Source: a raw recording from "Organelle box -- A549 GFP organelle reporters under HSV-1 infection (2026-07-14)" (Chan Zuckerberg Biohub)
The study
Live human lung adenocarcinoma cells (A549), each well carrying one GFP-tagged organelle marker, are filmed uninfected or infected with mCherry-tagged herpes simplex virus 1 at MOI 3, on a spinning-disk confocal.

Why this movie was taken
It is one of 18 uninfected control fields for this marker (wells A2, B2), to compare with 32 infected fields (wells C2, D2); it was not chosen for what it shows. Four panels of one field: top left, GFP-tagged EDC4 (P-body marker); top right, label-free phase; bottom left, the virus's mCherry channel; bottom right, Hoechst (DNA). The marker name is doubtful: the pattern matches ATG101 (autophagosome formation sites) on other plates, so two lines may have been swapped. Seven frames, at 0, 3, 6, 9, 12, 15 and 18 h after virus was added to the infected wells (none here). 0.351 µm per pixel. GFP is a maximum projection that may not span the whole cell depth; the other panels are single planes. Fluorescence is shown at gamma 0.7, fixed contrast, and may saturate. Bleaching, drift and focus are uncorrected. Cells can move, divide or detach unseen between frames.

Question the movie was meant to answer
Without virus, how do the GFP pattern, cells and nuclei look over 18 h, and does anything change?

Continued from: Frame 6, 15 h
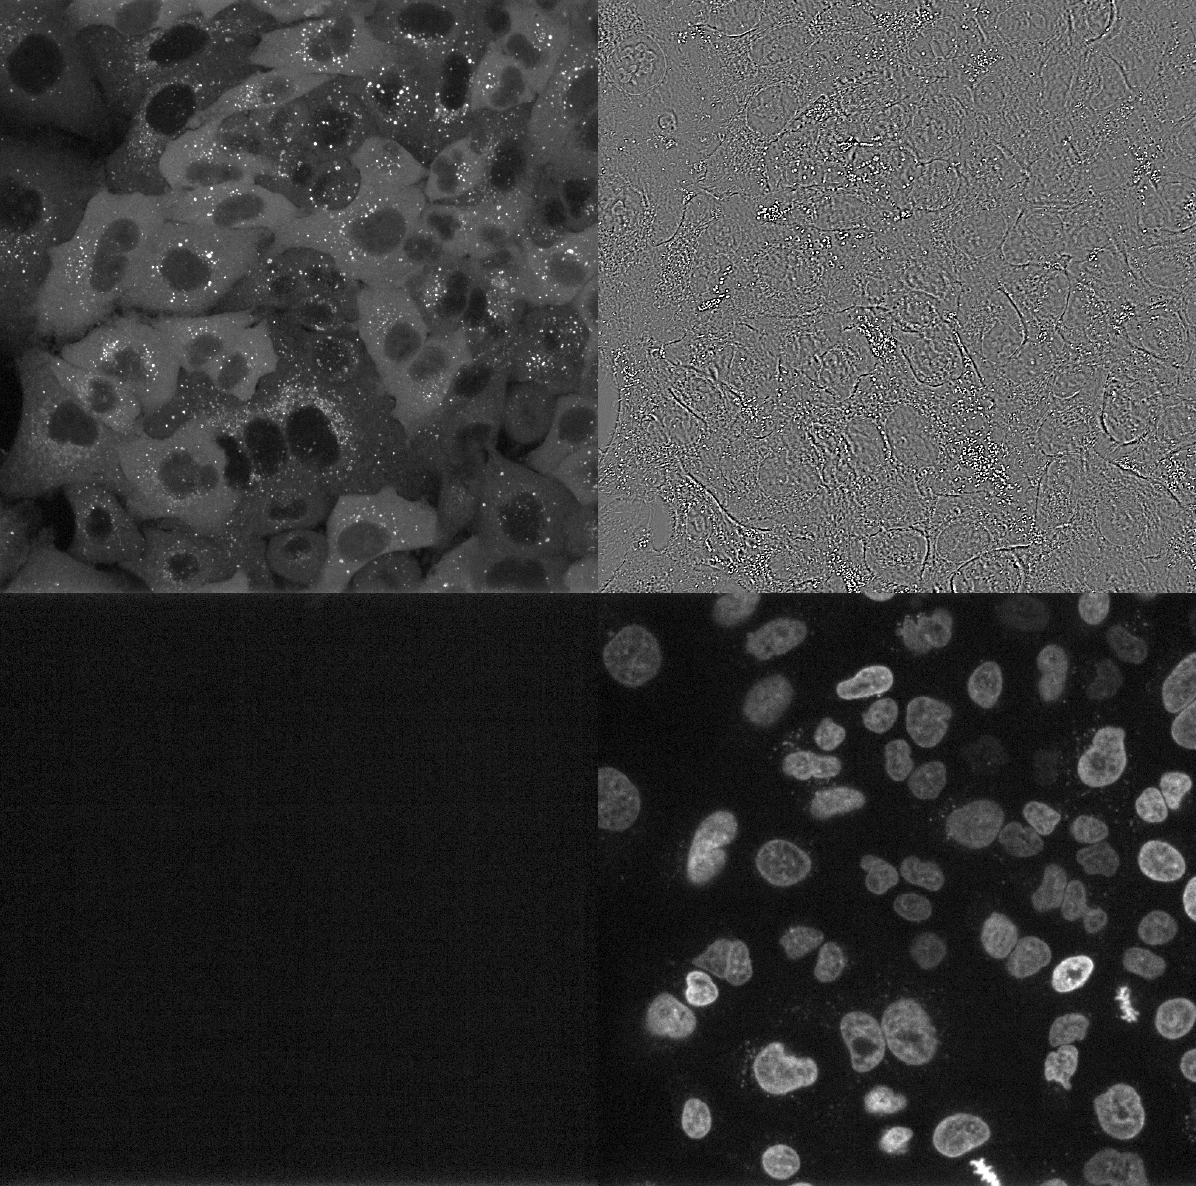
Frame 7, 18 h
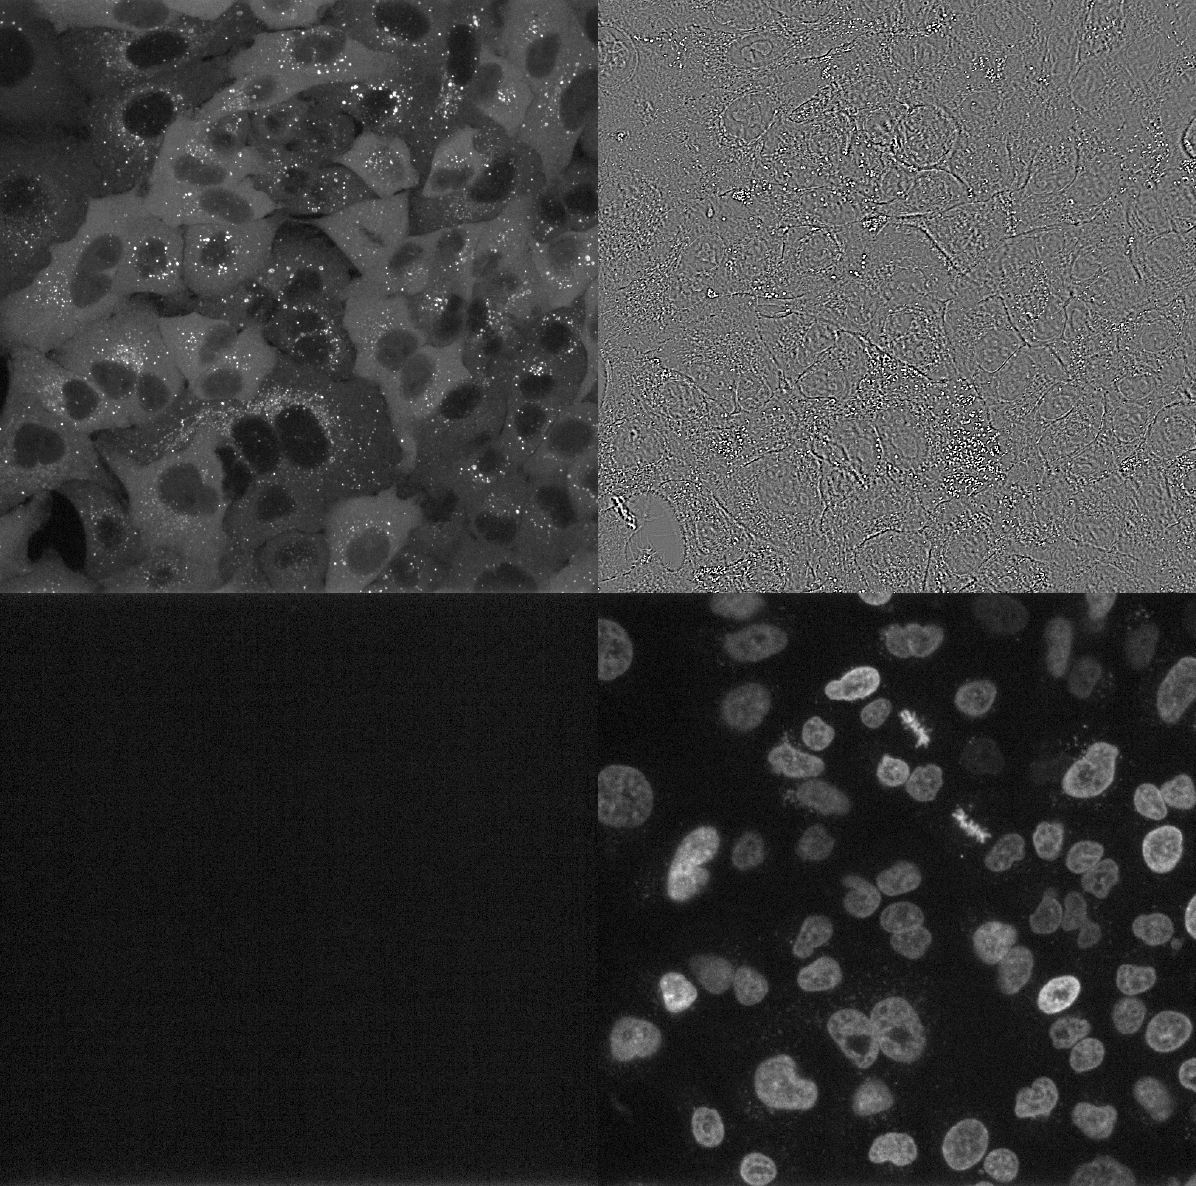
The uninfected cells are still cycling at 18 h. Two cells near the island's centre that had large interphase nuclei at 15 h now hold narrow metaphase plates. The lower one has lost most of its puncta and its GFP is nearly even, except along the plate, where the chromosomes themselves exclude the tagged protein. The single nuclei at left-centre and lower right have each given way to a pair, probably daughters. The left-centre pair carries dense puncta around and apparently over the nuclei, so the compartment rebuilds quickly after division. Both 15 h plates have gone; a nuclear pair near the lower-right one may be its daughters, but neighbours blur parentage.

The gap at the lower left has widened, so cells retracted or moved there despite the general closure. Refractile material beside it could be a dying cell or debris.

Without virus, then, the cells crowd and divide, interphase nuclei stay mostly intact, and the puncta persist, varying between cells and dispersing in mitosis. No mCherry appears. The marker's identity remains unresolved.

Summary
A549 cells form a cohesive epithelial sheet that spreads into free space and divides. The tagged protein has a diffuse cytoplasmic pool, excluded from interphase nuclei, and puncta often gathered beside them. Dividing cells flattened again and re-formed nuclei. A cell was in anaphase with a probable chromatin bridge at 3 h, and another was in prometaphase or metaphase at the lower edge at 6 h, leaving two nuclei by 9 h. A central prophase at 9 h gave two nuclei by 12 h, and two new plates appeared at both 15 h and 18 h. The giant cell of 0–6 h was replaced at 9 h by two cells, probably its daughters; their nuclei started about twice as large as other new daughters and regrew to well over 300 µm², so the line was probably polyploid. Nuclei rose from roughly 55 to at least 70 by approximate count, though cells also cross the field's border. Migration and spreading cut open space from about 14% of the field to about 1% by 15 h; a lower-left gap widened at 18 h. In several mitotic cells GFP became nearly even, and puncta surrounded the re-formed nuclei later; the anaphase cell still contained puncta.

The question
The movie answers this partly. Without virus, the tissue changes from an open island at 0 h to a crowded, still-dividing sheet at 18 h. Most interphase nuclei stay intact, cell death is not clearly seen, and mCherry stays at background in every frame; a cell that blebbed at 0 h spread and kept its nucleus. Interphase puncta persist and differ between cells, with no common gain or loss over time, but disperse in at least some mitoses (0, 6, 9, 12, 15 and 18 h). An infected field must therefore be compared cell by cell, accounting for mitosis and crowding. The movie cannot settle whether the marker is EDC4 or ATG101, and punctum counts depend on projection depth and focus.

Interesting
1. Puncta disperse in mitosis, perhaps unevenly. At 18 h the lower metaphase cell has lost its bright puncta, whereas some remain around the upper plate, and the 3 h anaphase cell has about as many as interphase cells. Puncta may return by anaphase, or overlapping neighbours may supply them. In other cells autophagosome synthesis is repressed at mitotic onset and restored after division (PMC7138195), so early return would be informative. Confidence: moderate for dispersal, low for variation. Test: full-depth imaging every few minutes, with DCP1A or ULK1 co-staining to identify the compartment.

2. The probable daughters of the 3 h bridged anaphase keep lobed nuclei, with a small extra DNA body separate by 12 h and still there at 18 h. Lasting lobes favour mis-segregation over ordinary early-G1 shape. Confidence: moderate. Test: track H2B and a lamin; stain for cGAS and γH2AX.

3. Two bright lower nuclei, probably sisters, enlarge from 0 h. A border lies between them at 0 h and a faint DNA thread joins them at 3 h; at 15–18 h they touch, apparently in shared cytoplasm. A lasting bridge may have made the final cut fail, leaving a binucleate cell, as reported when the abscission checkpoint fails (PMC5192180). Confidence: moderate for the bridge, low to moderate for the fusion, because overlapping cells could hide a border. Test: a membrane marker, with continuous tracking from mitosis.

